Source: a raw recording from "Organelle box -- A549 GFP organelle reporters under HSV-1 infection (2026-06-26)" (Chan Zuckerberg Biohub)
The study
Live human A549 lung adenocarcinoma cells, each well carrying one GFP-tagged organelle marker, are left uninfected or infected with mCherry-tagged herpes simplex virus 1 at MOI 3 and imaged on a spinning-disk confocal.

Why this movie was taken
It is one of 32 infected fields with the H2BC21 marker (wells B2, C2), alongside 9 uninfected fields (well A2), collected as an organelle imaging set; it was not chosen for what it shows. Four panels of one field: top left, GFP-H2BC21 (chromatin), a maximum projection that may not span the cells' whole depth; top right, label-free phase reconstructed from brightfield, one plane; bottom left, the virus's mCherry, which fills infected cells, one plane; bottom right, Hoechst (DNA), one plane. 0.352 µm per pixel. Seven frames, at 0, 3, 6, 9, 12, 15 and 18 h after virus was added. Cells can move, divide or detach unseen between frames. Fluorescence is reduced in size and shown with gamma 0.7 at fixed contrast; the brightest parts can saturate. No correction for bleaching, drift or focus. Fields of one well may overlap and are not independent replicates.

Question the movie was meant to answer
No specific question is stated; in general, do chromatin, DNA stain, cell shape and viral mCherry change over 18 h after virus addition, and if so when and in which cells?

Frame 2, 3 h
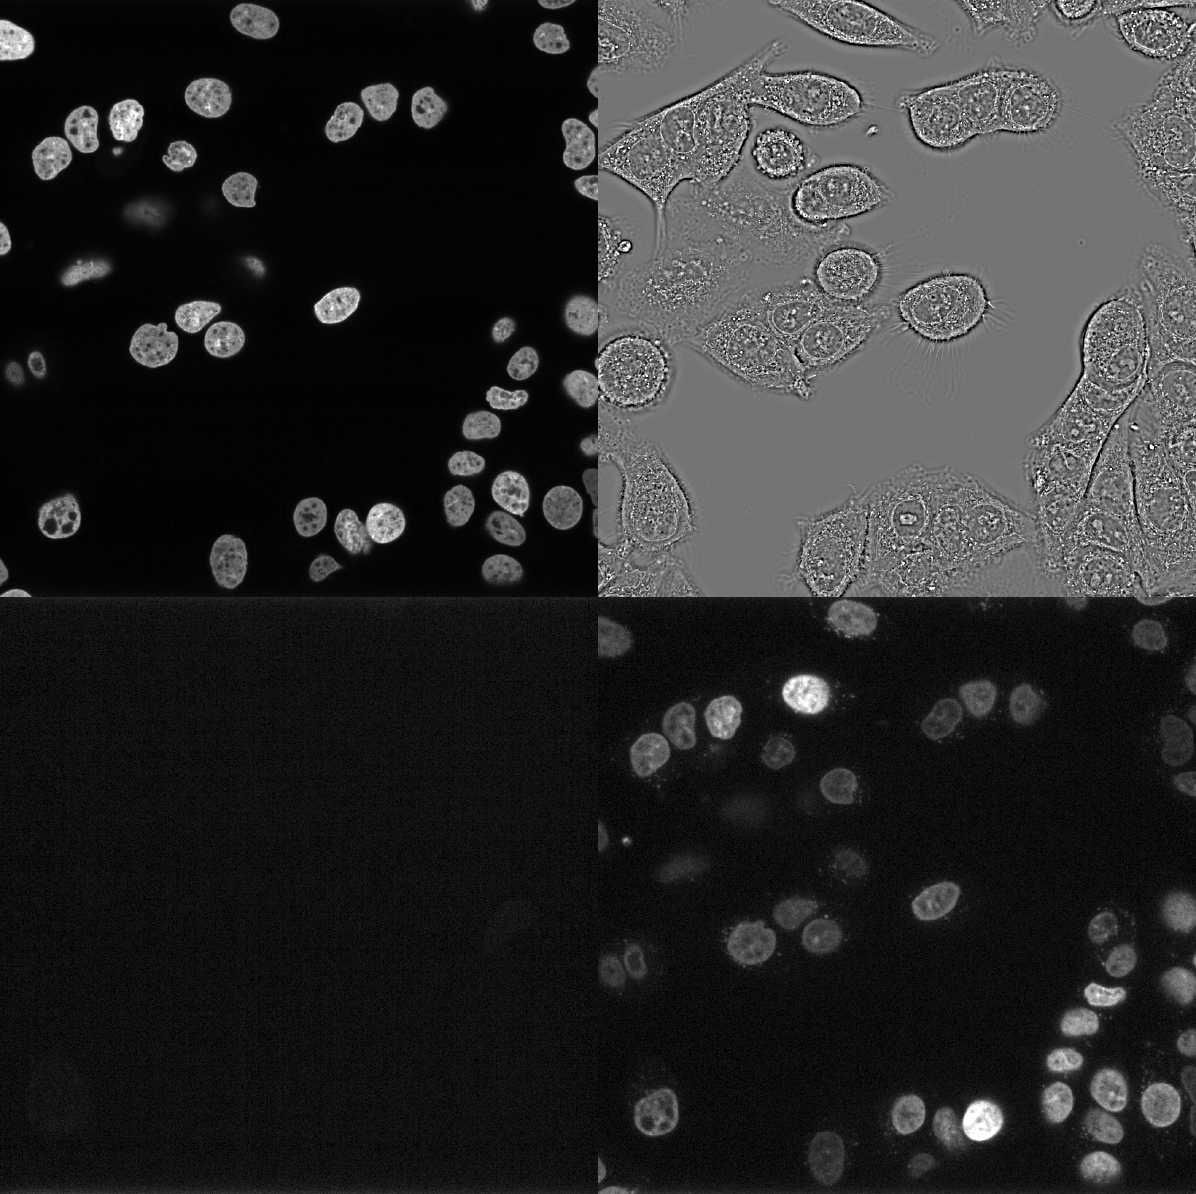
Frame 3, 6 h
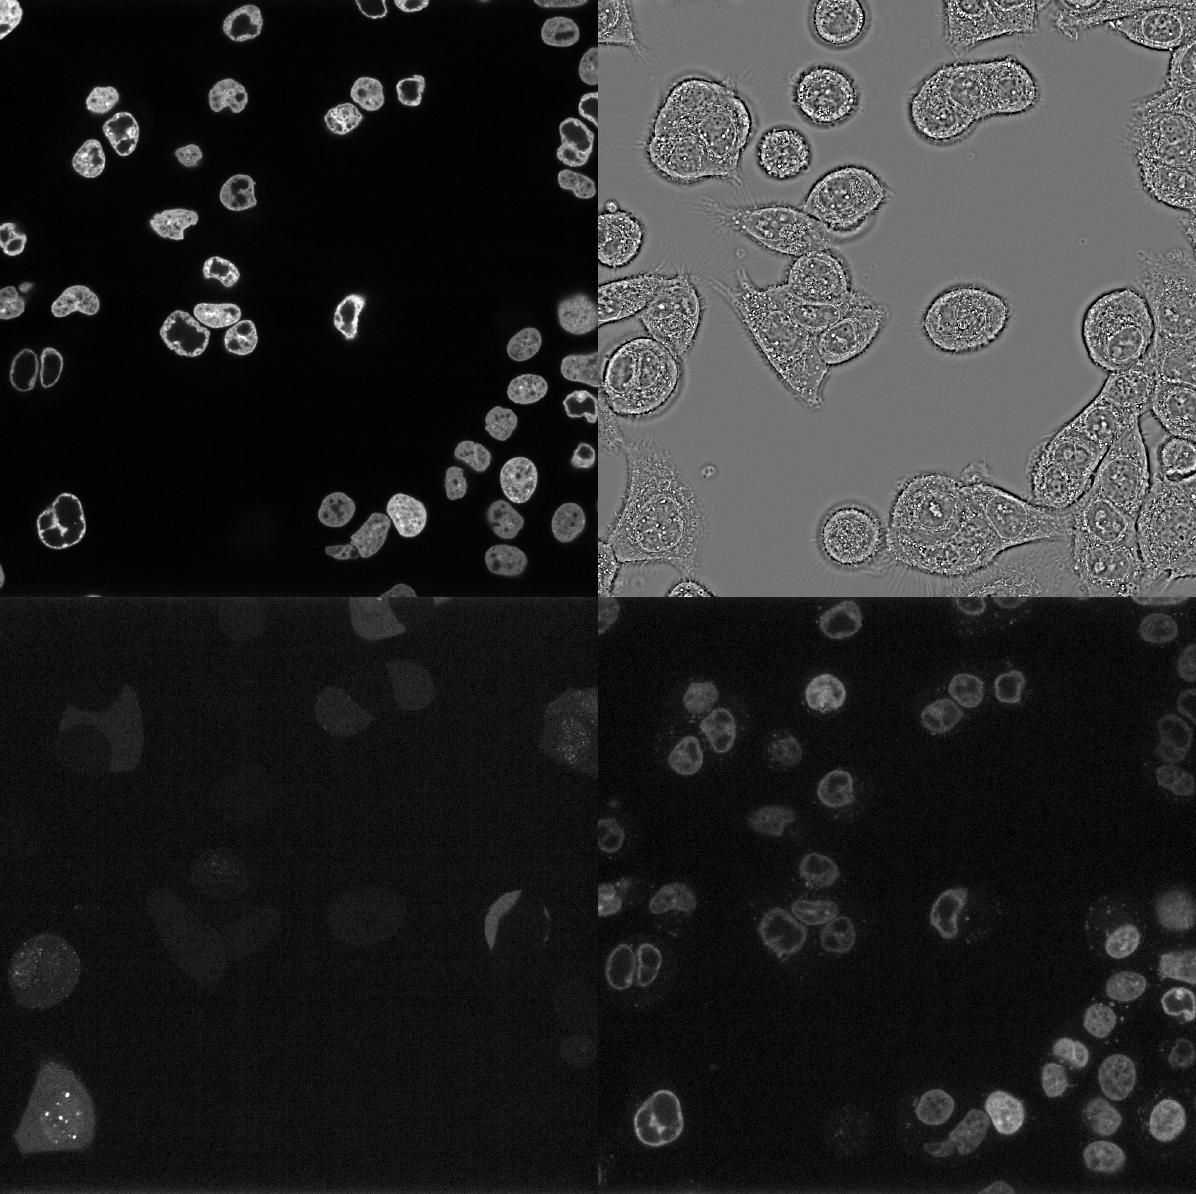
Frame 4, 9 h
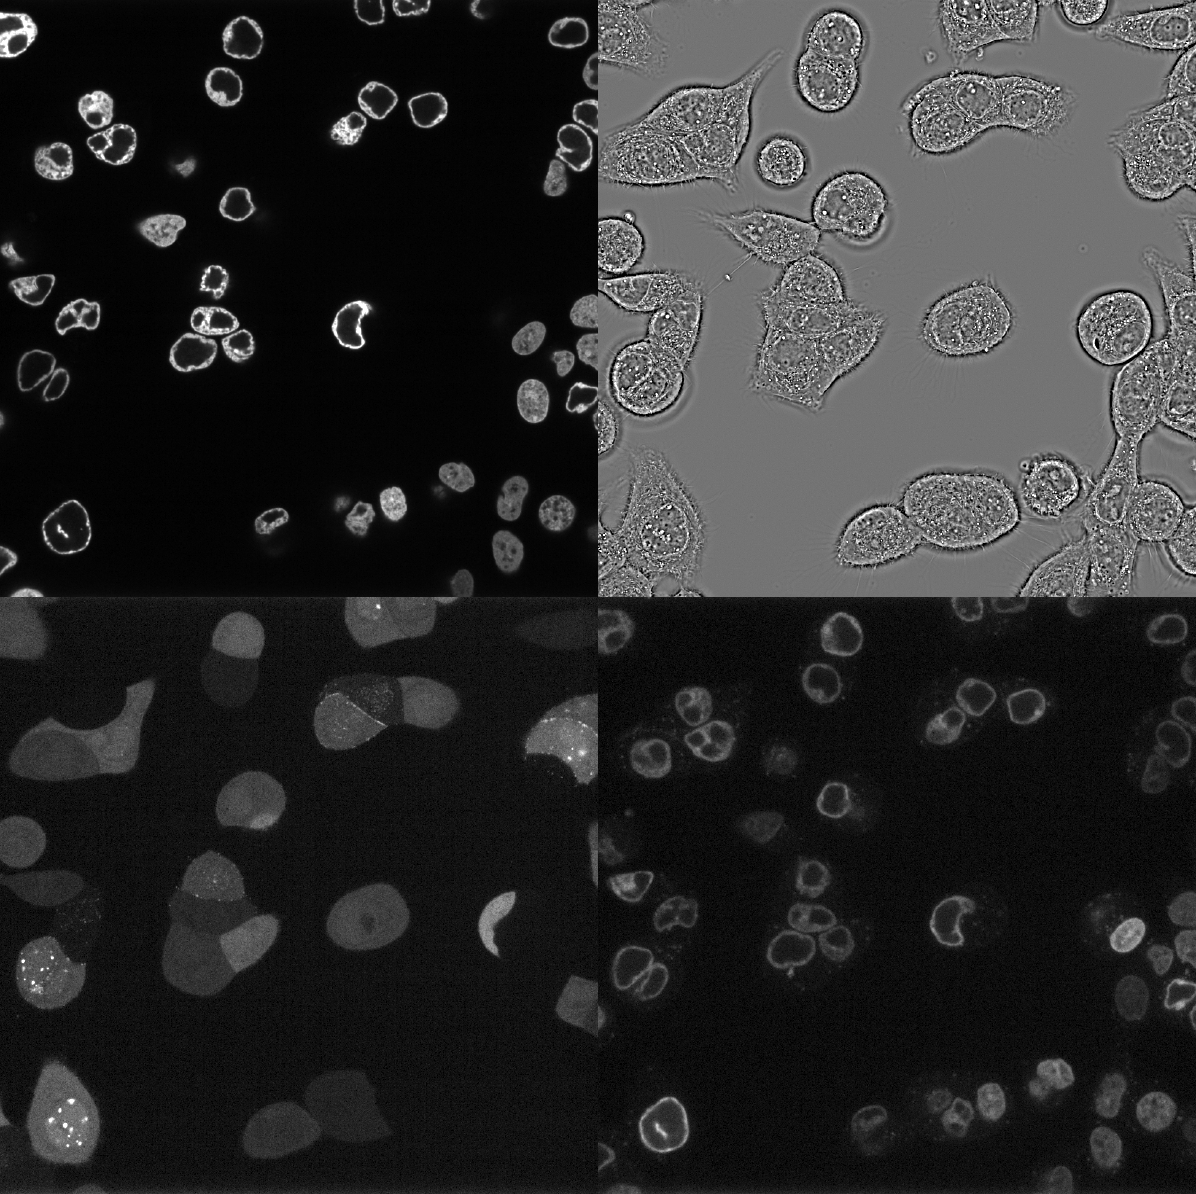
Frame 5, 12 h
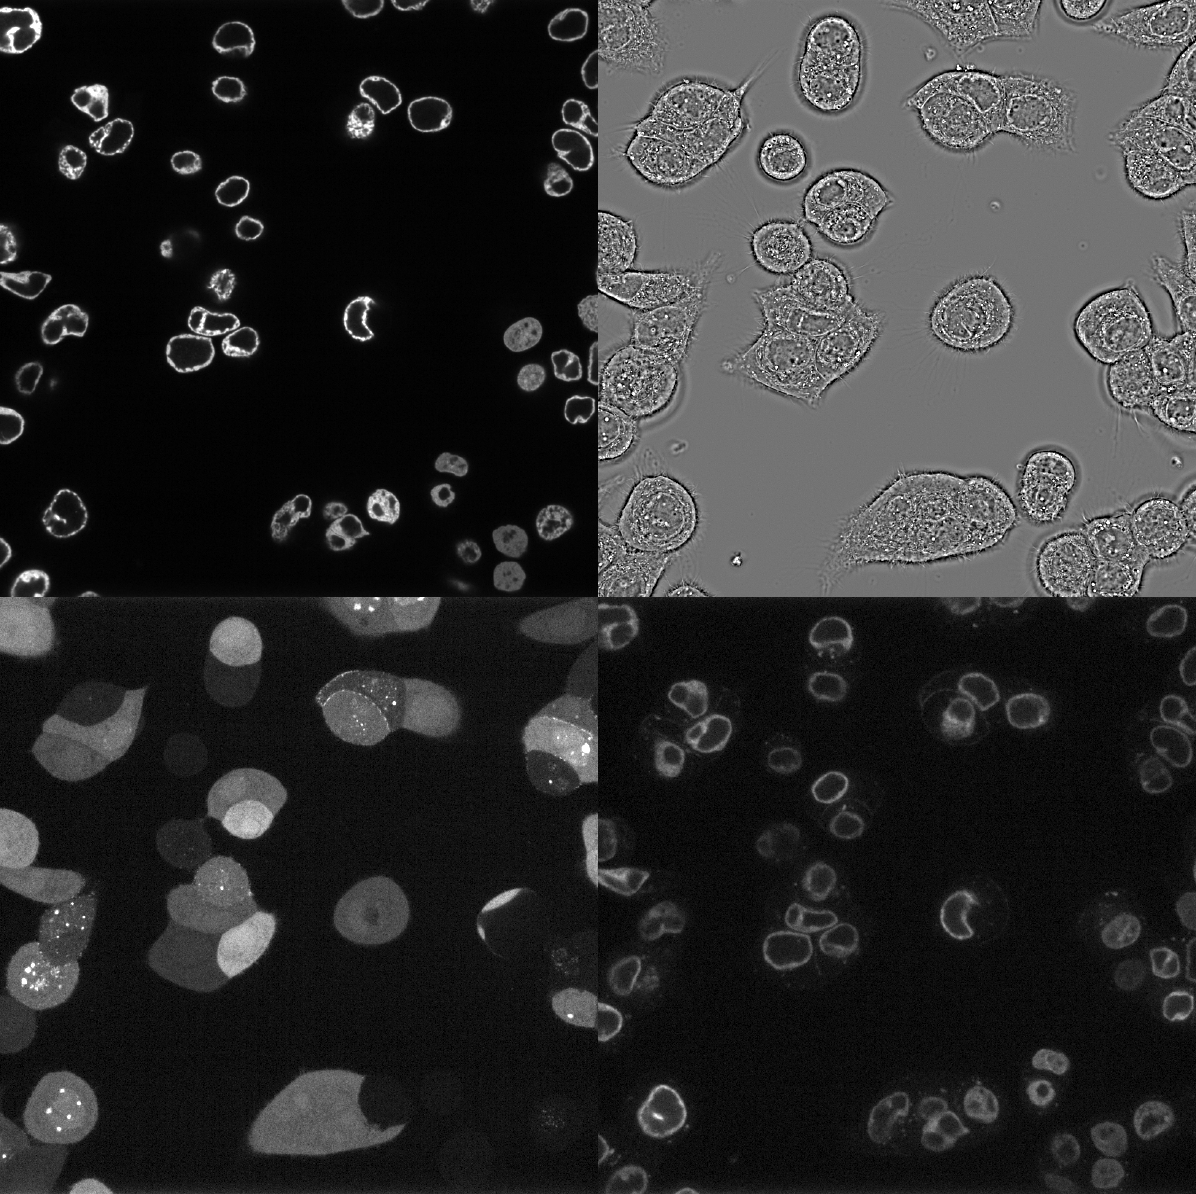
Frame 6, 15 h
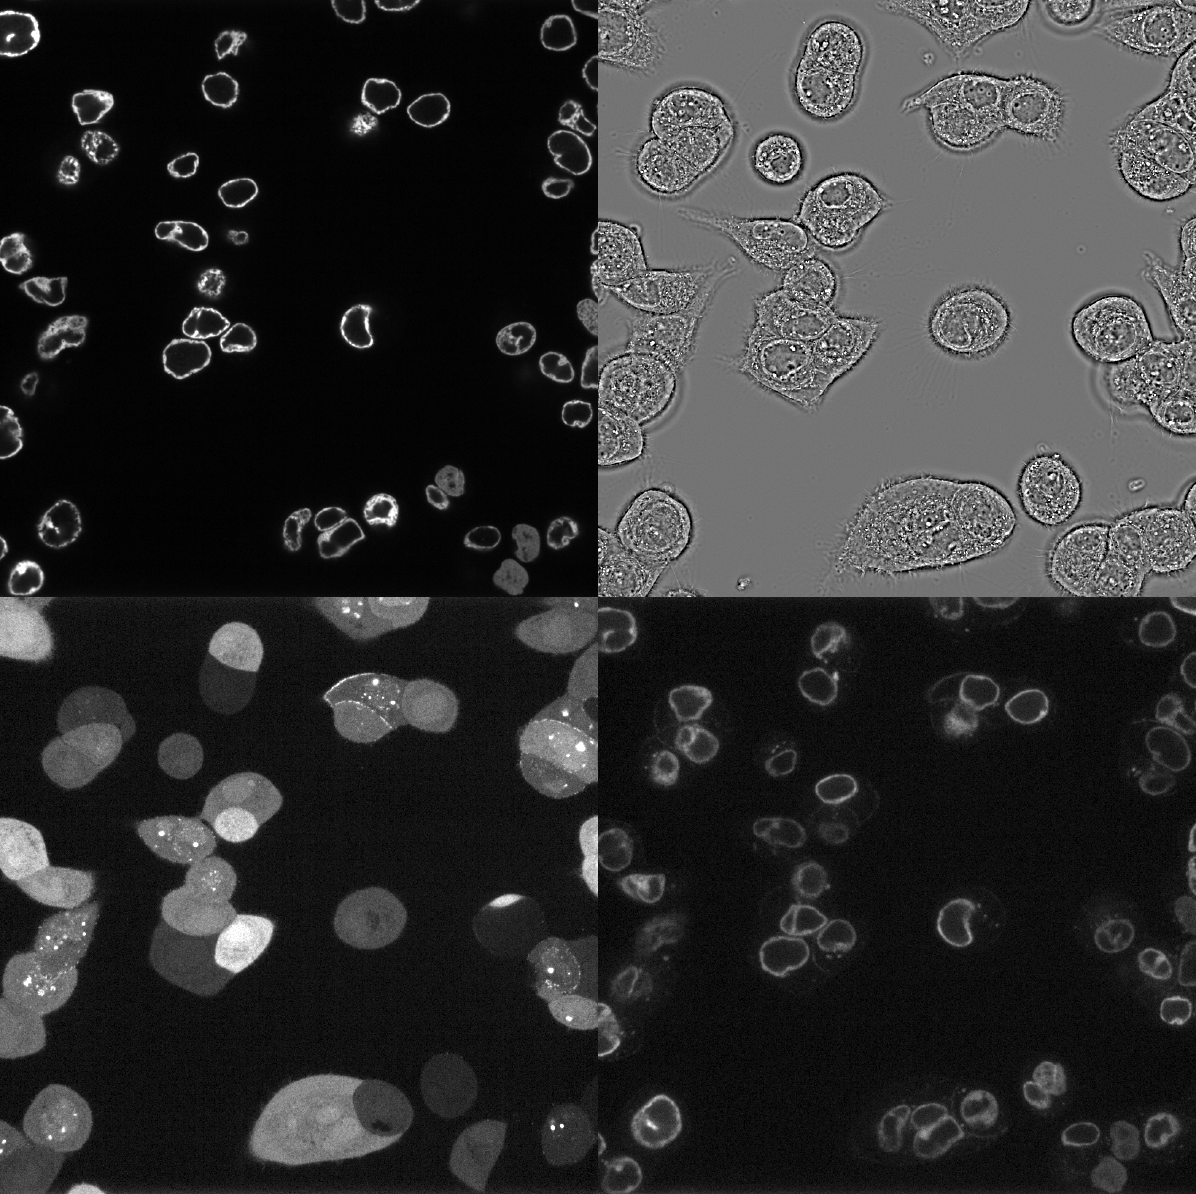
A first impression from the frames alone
An infected cell flattens into a bright mCherry crescent on its neighbour, then disappears as the neighbour turns positive. Seen: faint mCherry over one cell of the pair at 3 h; a bright crescent without a visible nucleus hugging a dim round cell at 6-9 h; a thin arc at 12 h and a small cap at 15 h; at 18 h the cap is nearly gone and the formerly dim cell is evenly positive. The dim cell's nucleus opens voids by about 15 h. Inference: the infected cell may be pushed around, invaded by, or consumed by its neighbour (cell-in-cell, engulfment or late fusion). The virus could then pass by direct contact, and some of the mCherry could be transferred instead of newly made. Simple overlap plus independent late infection is the main rival.

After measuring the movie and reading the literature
Infected cell slides out of view over neighbour
In one pair of cells, a herpes-infected cell that looks like a glowing crescent absorbed by its neighbour is more likely a whole cell draped over that neighbour and leaving the single imaged plane, while the neighbour turns on its own infection later; no depth images exist to prove it.

What cannot be settled comes first: mCherry was recorded in one plane every 3 h, so whether one cell lies over, around or inside the other is untested in depth, as is how the second cell caught virus. What follows concerns one event.

The picture is real. Two cells share a round knob from the start. At 3 h faint mCherry covers the upper one and its nucleus; at 6-9 h it is a bright crescent beside a dim round cell, then an arc, a cap and, at 18 h, a 39-pixel speck. The dim cell becomes evenly positive and its chromatin opens voids between 12 and 15 h.

The reading that the infected cell is invaded, consumed or fused is not supported. In 1 of 5 crescent frames, 9 h, a blurred H2B and Hoechst blob lies inside the crescent, without extra mCherry to explain it. Its edge blur, 0.137, resembles that of a nearby nucleus that left focus, 0.121, not an in-focus one, 0.400. The crescent is not emptied as it shrinks: mean mCherry climbs from 335 to 611 while its area falls from 1182 to 266 pixels, and at 18 h it is 571 against 123 in the cell beneath. mCherry never borders more than 57% of the rim in this plane.

The neighbour needs no donated mCherry: 8 of 27 other nuclei starting at a similar level rose as much in 3 h. Onset differences above 3 h are published for mCherry HSV-1, and chromatin displacement is known.

Against my reading: no nucleus can be called in the other 4 frames; the blob is small and faint and might be a shrunken nucleus; in the same last interval 0 of 4 comparable cells rose as fast; and the C_2_2 crescent shows only haze, no discrete nucleus.

A similar clean sequence occurs once, in C_2_2: nucleus in view at 9 h, nucleus-free crescent at 12 h, gone at 15 h. It is the same well. Neither B2 field shows the whole sequence, but each has a partly wrapped dark cell that would be a better cell-in-cell candidate. Uninfected fields cannot test it.

Overlap of two intact cells is about 78% likely, cell-in-cell about 10%, the rest shared by engulfment, fusion and other fates. Single-plane recording could by itself produce both the crescent and its disappearance, and a projection that may not span the cells could hide the nucleus. No paper accompanies the record, and limited searches found no HSV cell-in-cell report. The value is a caution against scoring such crescents as engulfment.

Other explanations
1. Cell-in-cell, the dim cell wrapped by or invading the infected cell: about 10%. For: a partial shell round a rounded cell; better wrapped examples, with a bent nucleus, in B_2_13 near (222,192) and B_2_4 near (116,133). Against: rim occupancy at most 57% in this plane, no vacuole seen in phase round the dim cell, which survives. Enclosure above or below the plane is untested.
2. Infected cell engulfed or digested by the neighbour: about 4%. For: the small faint 9 h nuclear blob. Against: the crescent is at the outer edge and its mCherry rises to 15 h.
3. Fusion with mixing: about 4%. For: the neighbour's last rise is fast, 0 of 4 peers match it. Against: a sharp step at 18 h (571 versus 123) and no second nucleus in the neighbour; fusion just before or after 18 h is not excluded.
4. Other, including lysis or detachment: about 4%.
Virus or some mCherry passed by contact is compatible with all of these and cannot be told. Bulk transfer is not required, and one plane cannot give a mCherry budget. Saturation is excluded for the crescent.

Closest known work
Nearest opened: PMC5671993 (passages), time-lapse of mCherry HSV-1 at MOI 5 with onset differing by more than 3 h between cells. Same: late cells beside early ones. Differs: the passages read do not treat overlapping cells or crescents. Left as new: nothing biological that is established, only the caution about single-plane crescents.
PMC6832731 (opened passages): H2B is displaced to the nuclear rim as replication compartments grow. Same: the chromatin voids. Differs: nothing on neighbours in the passages read.
PMC10907354 (opened, one passage): entosis review; the outer cell's NUCLEUS is crescent-shaped and the inner cell lies in a large vacuole. Differs: here the crescent is cytoplasm and no such vacuole is seen.
PMC3177890 (not opened, abstract): HSV-1 cell fusion and spread. Differs: no mixing is seen here.
Titles and openings returned in checks included no report of HSV-infected cell-in-cell structures; a limited search.

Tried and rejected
Bleed-through as the source of the 9 h blob: rejected, equal mCherry elsewhere in the crescent gives no H2B. Automatic blob peaks at 6 and 15 h: rejected, they fall at the edge of in-focus nuclei. Looking for a defocused nucleus in the C_2_2 crescent at 12 h: none found, counted against. Count of dim defocused H2B objects: higher at 18 h in infected fields (8-18) than uninfected (1 and 7), but it also picks up interiors of ringed nuclei and debris, so not relied on. Second C_2_2 event near (122,222): fusion or overlap, ambiguous, not used. mCherry budget between cap and neighbour: rejected, one plane only. First kinetics count included the knob itself; replaced by a check.

